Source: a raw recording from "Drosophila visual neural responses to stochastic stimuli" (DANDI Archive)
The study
The authors alter ion channel expression in single neuron types of the fly's motion-detection circuit and ask how the timing of excitatory and inhibitory inputs sets the speed tuning of motion detection. Direction-selective T4 cells (light edges) receive excitation from Mi1 and Tm3 and inhibition from Mi4 and the amacrine cell CT1.

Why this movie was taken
It is one recording of many, collected to measure how individual cell types respond to visual stimuli, with and without manipulation; Mi4 control flies were also recorded. Here a living female Drosophila has RNAi against the calcium channel cacophony in Mi4. Mi4 neurons in the optic lobe express GCaMP6f (brighter when calcium rises) and are imaged by two-photon at 930 nm. One fluorescence panel, 195 frames, 0 to 59.69 s, each averaging 4 raw frames (about 0.31 s, using the stated 13 Hz; the series header says 3 Hz, taken to be an error). It is an excerpt: raw frames 9051-9830 of 11577. Visual stimuli were used in the session, but what was shown during this clip is not stored. Frames appear already motion-corrected, so jumps or black margins may occur; stripes or uniform flicker are probably stray stimulus light. Lightly smoothed, fixed contrast, enlarged 2x; orientation uncertain, scale not recorded. Not chosen for its content; it may be uneventful.

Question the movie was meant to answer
Does GCaMP6f fluorescence in these Mi4 neurons change over the minute, and if so where, when and how fast?

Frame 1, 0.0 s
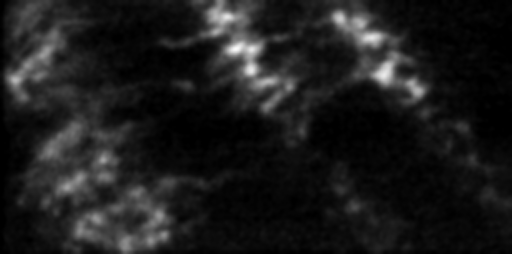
Mi4 neurons are columnar cells of the fly medulla, repeated roughly once per point in visual space. From other work, each has a cell body at the medulla's outer edge and a neurite with arbors in outer and inner layers; it depolarizes to light, with slow, sustained responses, and releases GABA onto T4 dendrites. That delayed inhibition, set against Mi1 and Tm3 excitation, helps shape T4's direction and speed tuning. Cacophony is the main presynaptic voltage-gated calcium channel, so its knockdown should reduce calcium entry and GABA release, and may also shrink or reshape the GCaMP6f signal. The recording tests what calcium dynamics remain.

Here the Mi4 arbors appear as two oblique rows of bright patches with thin neurites running between them, which fits two medulla layers joined within columns, though I can't tell which is outer or inner. The patches probably are clusters of neurites and synaptic swellings. The more diffuse, partly ring-shaped labelling beyond them is harder to assign; it could be other tissue expressing the driver. Brightness differs between arbors, but a single frame cannot separate resting calcium from indicator amount, neurite density or focal depth, so this is a baseline, not evidence of activity.

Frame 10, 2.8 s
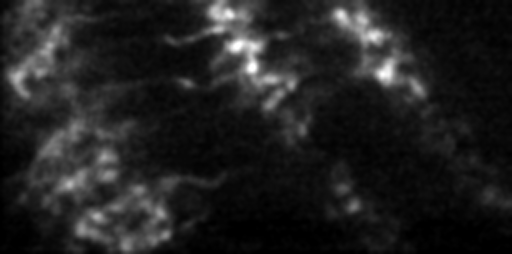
The Mi4 arbors show no abrupt calcium transient over these three seconds, but some small ones gain signal. The brightest patches of the left-hand row and the patch above the largest right-hand one hold nearly steady, while the isolated small arbors and the small arbor at the lower end of the left-hand row climb unevenly, by roughly 60%. The largest right-hand patch dips by about a fifth near 1.2-1.5 s and recovers by 1.8 s. No wave passes from column to column. GCaMP6f responds within a few hundred milliseconds, so a large depolarization in the main patches should have shown.

A slow calcium gain in the small arbors would suit Mi4's graded signalling. However, the faint arbors continuing the right-hand row lose their curved branches, and the lower neurite bridging the rows becomes less distinct, while neurites on the other side of the left-hand row sharpen. Opposite changes in neighbouring processes point to slight brain movement through the thin optical plane, which could also fill out small arbors.

Steady fluorescence in the main patches may mean steady input. Without the stimulus record or a control, it can't be credited to cacophony knockdown.

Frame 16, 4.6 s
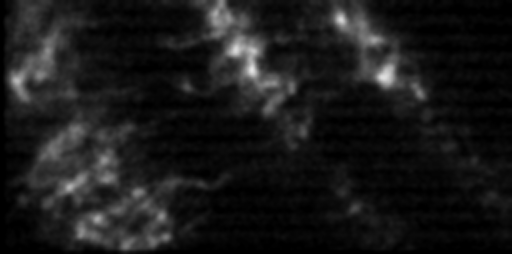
The Mi4 arbors begin a shared fall in fluorescence at the end of this interval. Both rows hold their level until 4.0 s. The patch above the largest right-hand one then drops by about a third over 4.3-4.6 s, the upper left-hand patches by 15-20%, and the isolated small arbors fade to little over half their level at 3.1 s. The largest right-hand patch changes much less.

Horizontal banding, probably stimulus light, strengthens from 4.0 s, just before the fall. Added light cannot darken arbors, so a drop in calcium, through lost excitation or new inhibition, is a plausible reading and is within GCaMP6f's range.

Movement also contributes. The whole field jumps at 4.6 s and thin neurites are lost in several places, which a small depth shift would explain: a process a fraction of a micron wide slips out of the plane easily. If movement were the whole cause, the arbors should recover when the field returns; if calcium has fallen, they should stay dim. The neurites' path, where visible, still suggests two layers linked by columnar processes.

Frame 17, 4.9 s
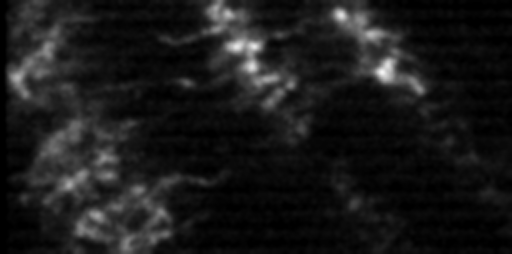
The Mi4 arbors stay dim after the brain moves back, which favours a real fall in calcium over a passing loss of focus. Within one frame the field returns to position, outlines sharpen and thin neurites reappear on both sides of the left-hand row, one extending toward the right-hand row. Yet the patch above the largest right-hand one regains only a little, and the upper left-hand patches, the arbors at the lower end of that row and the isolated small arbors do not recover.

The banding persists through this frame. If it is stimulus light, Mi4 cells may be in a stimulus state that gives them less excitation or more inhibition, but what was shown is unknown.

Movement did add to the single-frame loss at 4.6 s: the small arbor at the lower end of the right-hand row rebrightens and rejoins its neighbour as the field returns. One frame is too short to exclude a remaining small depth change.

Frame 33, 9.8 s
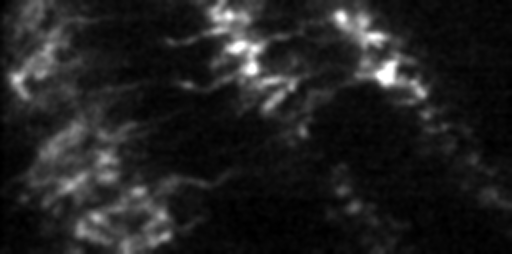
The Mi4 arbors stay at their lowered level until about 9.2 s, then brighten together within roughly half a second, the clearest shared calcium rise so far. The hairpin-like arbor at the lower end of the left-hand row and the upper patch of that row sink slowly to 8.9 s. By 9.8 s the patch above the largest right-hand one, the upper left-hand patches, the hairpin arbor and the isolated small arbors have gained about half again or more, and the largest right-hand patch gains by about a third. The diffuse and ring-shaped labelling changes less.

The rise comes as the banding fades, the reverse of the fall near 4.3 s. The dark background does not rise in proportion, so added stray light is a poor explanation. A rise this fast is within GCaMP6f's range, and near-simultaneous brightening in both layers could reflect graded depolarization spreading through each column. If so, some calcium entry remains despite cacophony knockdown, though not how much was removed.

Linking neurites and the faint continuation of the right-hand row also sharpen, so a shift toward better focus may add to the gain.

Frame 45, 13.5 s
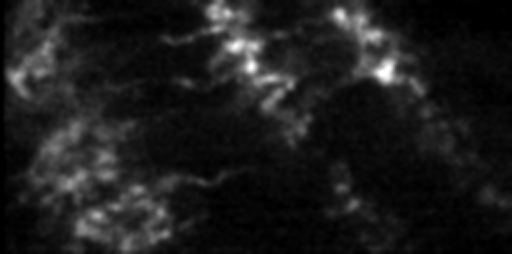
The Mi4 arbors hold most of the rise seen at 9.8 s for the next four seconds, as a sustained calcium elevation would. The patch above the largest right-hand one fluctuates but is still near its peak at 12.3 s, and the hairpin arbor keeps its level through 13.5 s. The upper left-hand patches soften slightly, while the largest right-hand patch stays bright. Banding is weak or absent over the same period. Sustained output would suit Mi4, which signals with slow, graded voltage.

Movement is superimposed. The short arbor beside the largest right-hand patch loses about a third of its signal, mostly after 11.1 s, and the row's continuation loses fine branches, while the small arbor just below the hairpin becomes fuller. A neurite leaving the ring-shaped labelling can be followed further as other linking neurites fade. Opposite changes with altered outlines fit a slightly shifting optical plane, but do not account for the level shared by the other arbors.

The largest patch reaches the display's ceiling in places, which could mask modest changes there.

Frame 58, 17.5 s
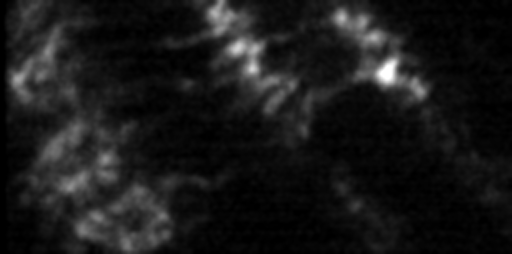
The Mi4 arbors lose the sustained signal they held since 9.8 s, in a second shared fall beginning about 14.5 s. The patch above the largest right-hand one drops by about a fifth by 14.8 s and then stays low. The upper left-hand patches, the hairpin arbor and the isolated small arbors decline with it over one to two seconds. The small arbor just below the hairpin, fullest near 13.8 s, also fades. Banding returns just before this fall, as it did near 4.3 s, about ten seconds earlier, so a stimulus change that lowers Mi4 calcium is a reasonable guess.

The largest right-hand patch does not share the timing: it stays full to 15.7 s, falls back by 16.9 s and is fuller again at 17.5 s. The neurite linking it to the lower end of the left-hand row is clear at 15.4 and 17.5 s, while the one leaving the ring-shaped labelling fades. The plane probably shifts between nearby depths, cutting the same column differently. Movement may therefore add to the slower dimming, but the linking neurite remains clear while arbors in both rows dim, so general blur cannot explain it.

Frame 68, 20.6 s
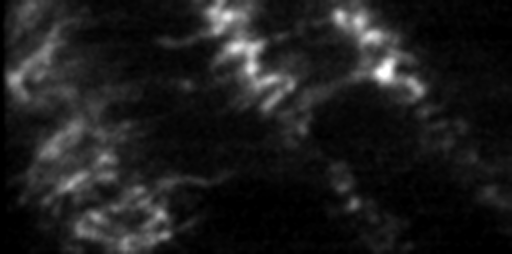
The Mi4 arbors brighten together again, about ten seconds after the rise at 9.2-9.8 s. They stay low through 18.8 s. From 19.1 s, as the banding fades, the patch above the largest right-hand one gains about a third within one frame and half again by 20.6 s, the hairpin arbor gains by 19.7 s, and the isolated small arbors climb from 19.4 to 20.3 s. The upper left-hand patches rise more gradually. The earlier decline was therefore neither bleaching nor a lasting loss of signal.

A second rise at the same point in the banding cycle suggests a calcium response linked to the stimulus, though the stimulus itself is unknown. The largest right-hand patch gains little, so neighbouring arbors do not respond alike.

Movement still contributes. Most processes blur at 19.1 s, so part of the next frame's gain is recovered focus. The hairpin's limbs then separate more cleanly, and by 20.6 s the linking neurite is broader and the ring-shaped labelling looks flattened. But signal by 20.3-20.6 s is well above the level before that blur.

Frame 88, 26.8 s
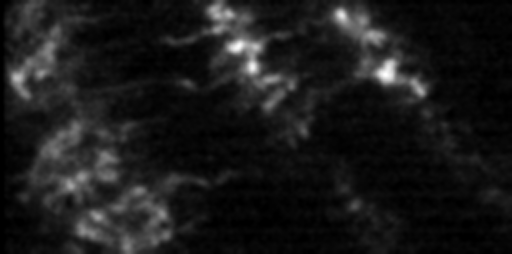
The Mi4 arbors hold their raised signal from 20.6 to 24.6 s, then fall together as banding returns. The patch above the largest right-hand one is still at its plateau at 24.6 s, loses about a quarter by 25.2 s, and a third by 25.8 s. The upper left-hand patches, the hairpin arbor and the isolated small arbors decline over the same one to two seconds. Banding becomes clear at 24.3 s, just before the fall. This is the third fall to follow returning banding, at intervals of about ten seconds, so lower Mi4 calcium during the banded part of a stimulus cycle is the likely reading.

Fine neurites beyond the left-hand row remain sharp, so general blur is not the cause. A small depth change probably contributes: the side branch above the largest patch fades after 24.6 s and its linking neurite thins. The largest patch dips at 23.7 s, peaks at 24.6 s and then returns near its earlier level, so it follows the cycle poorly.

Neurites also run from the left-hand row toward the diffuse labelling, and by 26.8 s one nearly reaches it. Some of that tissue may belong to the same columnar neurons, though direct continuity isn't shown.

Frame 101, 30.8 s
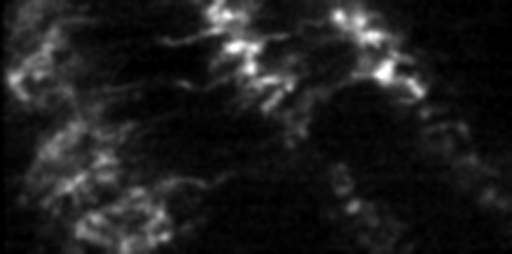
The Mi4 arbors stay low to about 29.2 s, then brighten for the third time at ten-second spacing. As the banding ends near 29.5 s, the patch above the largest right-hand one rises by more than half over roughly a second. By 30.8 s the upper patches of both rows, the hairpin arbor, the isolated small arbors and the continuation of the right-hand row have all gained, while the diffuse and ring-shaped labelling changes much less.

This follows the rises near 9.5 and 19.4 s, so a shared calcium response locked to a repeating stimulus is now more likely than chance movement. Added light cannot explain a gain confined largely to arbors. The end of banding need not mean a dark screen: background flickers irregularly in the unbanded frames, so a response to changing light remains possible for a cell that depolarizes to light. Release from inhibition is another guess.

Movement still contributes: the field shifts at 30.2 s, the largest right-hand patch is fullest near 29.5 s and then shrinks as its neighbours brighten, and curved branches newly resolve in the faint arbors.

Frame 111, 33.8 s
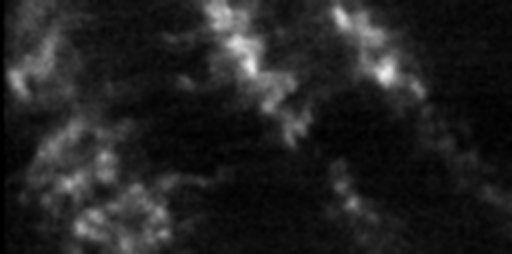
The Mi4 arbors hold the level reached at 30.8 s, the third plateau of this kind, with a single blurred frame at the end rather than a fall. The main patches of both rows stay bright through 33.5 s, apart from a brief softening at 31.7 s, and the upper left-hand patches even gain. Banding is absent and the background flickers irregularly, as on the earlier plateaus. Sustained calcium elevation fits Mi4's graded signalling.

The small arbor just below the hairpin behaves differently: it climbs from 30.8 s and by 33.2 s, in still-sharp frames, has gained about two-thirds. It also grew late in the earlier plateaus, near 13.8 and 23 s. A slower local calcium rise is possible, as is a gradual depth shift that brings more of this arbor into the plane.

At 33.8 s outlines blur throughout, the hairpin's limbs merge and linking neurites nearly vanish, while overall arbor brightness hardly drops. This is brain displacement within the averaged frame, not calcium decay.

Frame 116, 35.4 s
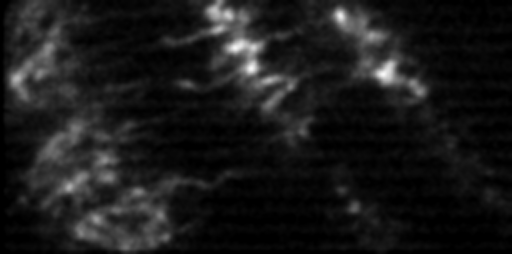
The Mi4 arbors recover their outlines by 34.2 s, then dim together in a fourth shared fall. In that frame the hairpin's limbs separate and linking neurites return, so 33.8 s was a displacement, not a decay. From 34.5 s, as banding returns, the patch above the largest right-hand one falls by about a quarter by 35.4 s. The upper left-hand patches fall more slowly, the hairpin arbor by a fifth, and the isolated small arbors by almost half. The largest right-hand patch also dims, by about 15%.

The arbor just below the hairpin is fullest at 34.2 s, in a sharp frame, and then loses about 40% in a second. Its gain therefore does not depend on the blur, and its fall keeps pace with the others. A calcium fall of this speed is within GCaMP6f's range. Inhibition or loss of excitation at a stimulus change is conceivable, but the stimulus is unknown.

Fine neurites beyond the left-hand row stay sharp, so blur is not the cause, though the ring-shaped labelling looks flatter by 35.4 s and a small change of plane may add to the losses.

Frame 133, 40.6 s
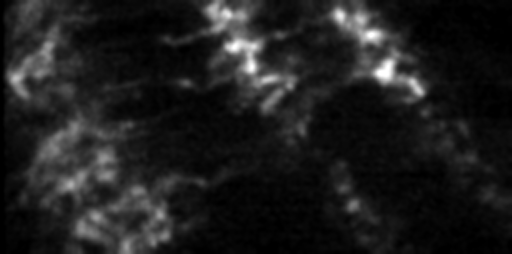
The Mi4 arbors stay low through 38.8 s, then brighten for the fourth time, again about ten seconds after the previous rise. The patch above the largest right-hand one gains from 39.1 s, levels off briefly, and by 40.6 s is about 70% above its lowest level. The upper left-hand patches, the isolated small arbors and the continuation of the right-hand row follow, mostly by 40.6 s. The diffuse and ring-shaped labelling changes much less.

The banding fades at 39.4-39.7 s, as it did with the rises near 9.5, 19.4 and 29.5 s. Such regular timing is expected of a response to a repeating stimulus and hard to obtain from random movement. Since the unbanded periods have irregular background flicker, Mi4 may be responding to changing light; release from surround inhibition is another guess.

Movement still contributes. The field jumps at 38.8 s with general softening, the side branch and linking neurite of the largest patch reappear by 39.4-39.7 s, and that patch recovers gradually from 36.6 s, well before the others. A displacement locked to the stimulus is not excluded.

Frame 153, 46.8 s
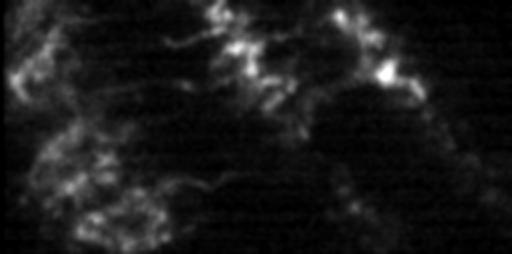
The Mi4 arbors hold the gain of 40.6 s for about four seconds, then lose it quickly as banding returns. The patch above the largest right-hand one fluctuates around its plateau through 44.6 s, then falls by about a quarter between 44.6 and 45.2 s. The upper left-hand patches and the hairpin arbor stay high to 44.6 s and decline over the next one to two seconds. The isolated small arbors weaken a little from 43 s and drop further by 45.2 s. The diffuse and ring-shaped labelling falls less.

Banding reappears faintly at 44.3-44.6 s and is clear by 45.5 s, so it precedes the main fall by a fraction of a second, as near 4.3, 14.5, 24.6 and 34.5 s. A plateau ended by a stimulus change fits better than a spontaneous slow decay: GCaMP6f would follow a fall in calcium within about a second, and sustained input would keep Mi4's graded calcium raised until then.

The largest patch doesn't follow, staying near its plateau level to 46.8 s. The side branch above it fades while its linking neurite becomes clearer, so a shifting plane still contributes.

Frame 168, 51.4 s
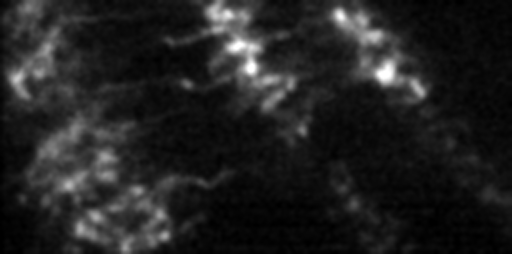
The Mi4 arbors brighten again almost exactly when a ten-second cycle predicts, adding to the evidence for a recurring calcium response. The patch above the largest right-hand one keeps fading to 49.2-49.5 s, while banding persists. By 49.8-50.2 s, just as the banding disappears, that patch has recovered, and the upper left-hand patches, the isolated small arbors and the row's continuation gain through 51.1 s. The patch then holds its level to 51.4 s. A rise within about half a second followed by a plateau suits a fast change in input and sustained, graded depolarization. The diffuse and ring-shaped labelling changes much less, so altered stray light is a poor explanation.

The linking neurite of the largest patch does not brighten with this rise, as it did at 39.4-39.7 s, so better focus is not a shared cause. Yet that patch shrinks as a curved side branch appears, then refills by 51.4 s, so movement persists, perhaps itself locked to the stimulus.

Banding's end need not mean a darker screen, so a light-driven response remains possible.

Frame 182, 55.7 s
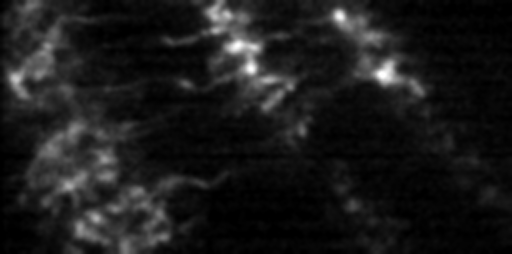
The Mi4 arbors hold a plateau until about 54.5 s, then lose signal for the sixth time at ten-second spacing. The patch above the largest right-hand one dips at 52.6-53.5 s, recovers by 53.8-54.2 s, and then falls by about a third to 55.7 s as banding returns from 54.5-54.8 s. The hairpin arbor and upper left-hand patches decline more gently. The isolated small arbors, low at 51.7-52.6 s, regain signal by 54.2 s and dim again by 55.7 s. The diffuse and ring-shaped labelling falls less. Inhibition or loss of excitatory drive at a stimulus change would fit this fall in graded Mi4 calcium, but the stimulus is unknown.

Movement interrupts the plateau: near 53.5-53.8 s outlines blur and the ring-shaped labelling distorts, then both recover by 54.2 s. The largest patch shrinks near 52.6-52.9 s, refills by 55.1 s and shrinks slightly again, so it doesn't simply follow its neighbours. With fine neurites beyond the left-hand row still sharp, general blur can't explain the final dimming, though a small depth shift could.

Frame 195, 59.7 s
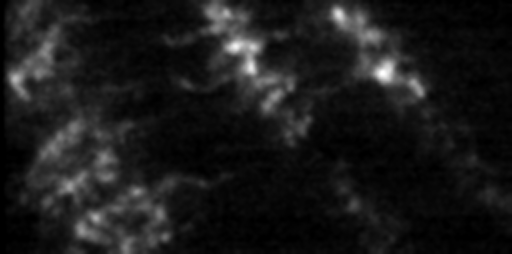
The Mi4 arbors stay at their lower level while banding persists, and the clip ends just as the next rise would be due. The patch above the largest right-hand one and the isolated small arbors remain low through 59.1 s and are hardly changed at 59.7 s, when the banding first weakens. Earlier rises unfolded over roughly half a second to a second around the banding's end, so the missing rise does not argue against the cycle.

The arbor below the hairpin does fill out, from 57.8 to 59.1 s while banding persists. Because this gain falls in the dim half of the cycle, unlike its earlier ones, displacement probably explains it. At 59.7 s linking neurites fade and the ring-shaped labelling changes outline, so the plane is still moving.

Over the minute, most Mi4 arbors alternate between about five raised and five lowered seconds, with rises and falls of roughly a second locked to the banding. A calcium response to a repeating stimulus is the best explanation, with movement superimposed and stimulus-locked displacement not fully excluded. Without stimulus timing and control flies, neither the cycle's cause nor cacophony's contribution can be determined.

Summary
Mi4 neurons are columnar medulla cells. From other work, they depolarize to light and release GABA onto T4 dendrites [PMC8891015], supplying delayed inhibition that helps shape T4's tuning. Cacophony knockdown should reduce presynaptic calcium entry. Here the Mi4 arbors form two rows joined by thin neurites, probably two layers of the same columns.

Most arbors alternated between raised and lowered signal with a period of about ten seconds throughout the clip. They were high at the start, rose near 9.5, 19.4, 29.8, 39.6 and 49.8 s, and fell from about 4.3, 14.5, 24.9, 34.5, 44.9 and 54.8 s. Each level lasted about five seconds. Falls followed the appearance of banding and rises came as it ended; the clip stops just as a further rise would be due. Brain displacement was superimposed, notably at 4.6, 19.1, 30.2, 33.8, 38.8 and 53.5-53.8 s.

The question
Yes, fluorescence changes, and calcium is the best explanation. The raised level exceeded the lowered one by about 55% in the isolated small arbors, 45% in the patch above the largest right-hand one, 30% in the upper left-hand patches and hairpin arbor, 12% in diffuse and ring-shaped labelling, and under 5% in the largest right-hand patch. Rises and falls mostly took about half a second to two seconds. The dark background hardly changed in mean level, so added light cannot explain the gains, and arbors were no sharper when bright, so focus alone is a poor explanation. A slight displacement between the two halves of the cycle means stimulus-locked movement still could contribute. Without stimulus timing or matched controls, nothing can be credited to cacophony knockdown: two of three control clips examined showed no comparable cycle, and one showed a similar period with different timing relative to banding, but stimuli and movement differed.

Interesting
1. Mi4 arbors were brighter in the unbanded half of the cycle, when background flickered irregularly from frame to frame. This half may be a changing stimulus and the banded half a steady one, or brightening may be release from inhibition. Confidence is high for the cycle, low for the cause. Aligning traces to the stimulus log and mapping each column's receptive field would test it.

2. Neighbouring arbors behaved differently: the patch above the largest right-hand one followed every cycle, but the largest did not. Display saturation is not the whole reason, since its unsaturated rim hardly cycled either. Columns may see different local contrast, or compartments may differ in calcium entry. Confidence is low, since depth competes. Volumetric imaging of identified single Mi4 cells, with a calcium-insensitive reference label and local stimuli, would separate these.

3. The arbor below the hairpin grew late in several raised periods, fullest near 13.8, 23.1 and 34.2 s, but also filled out at 57.8-59.1 s while the others were low. The first could be a slower local calcium rise; the last is probably displacement. Confidence is low. Tracking behaviour while imaging the reference label would test whether it is linked to movement or stimulus.

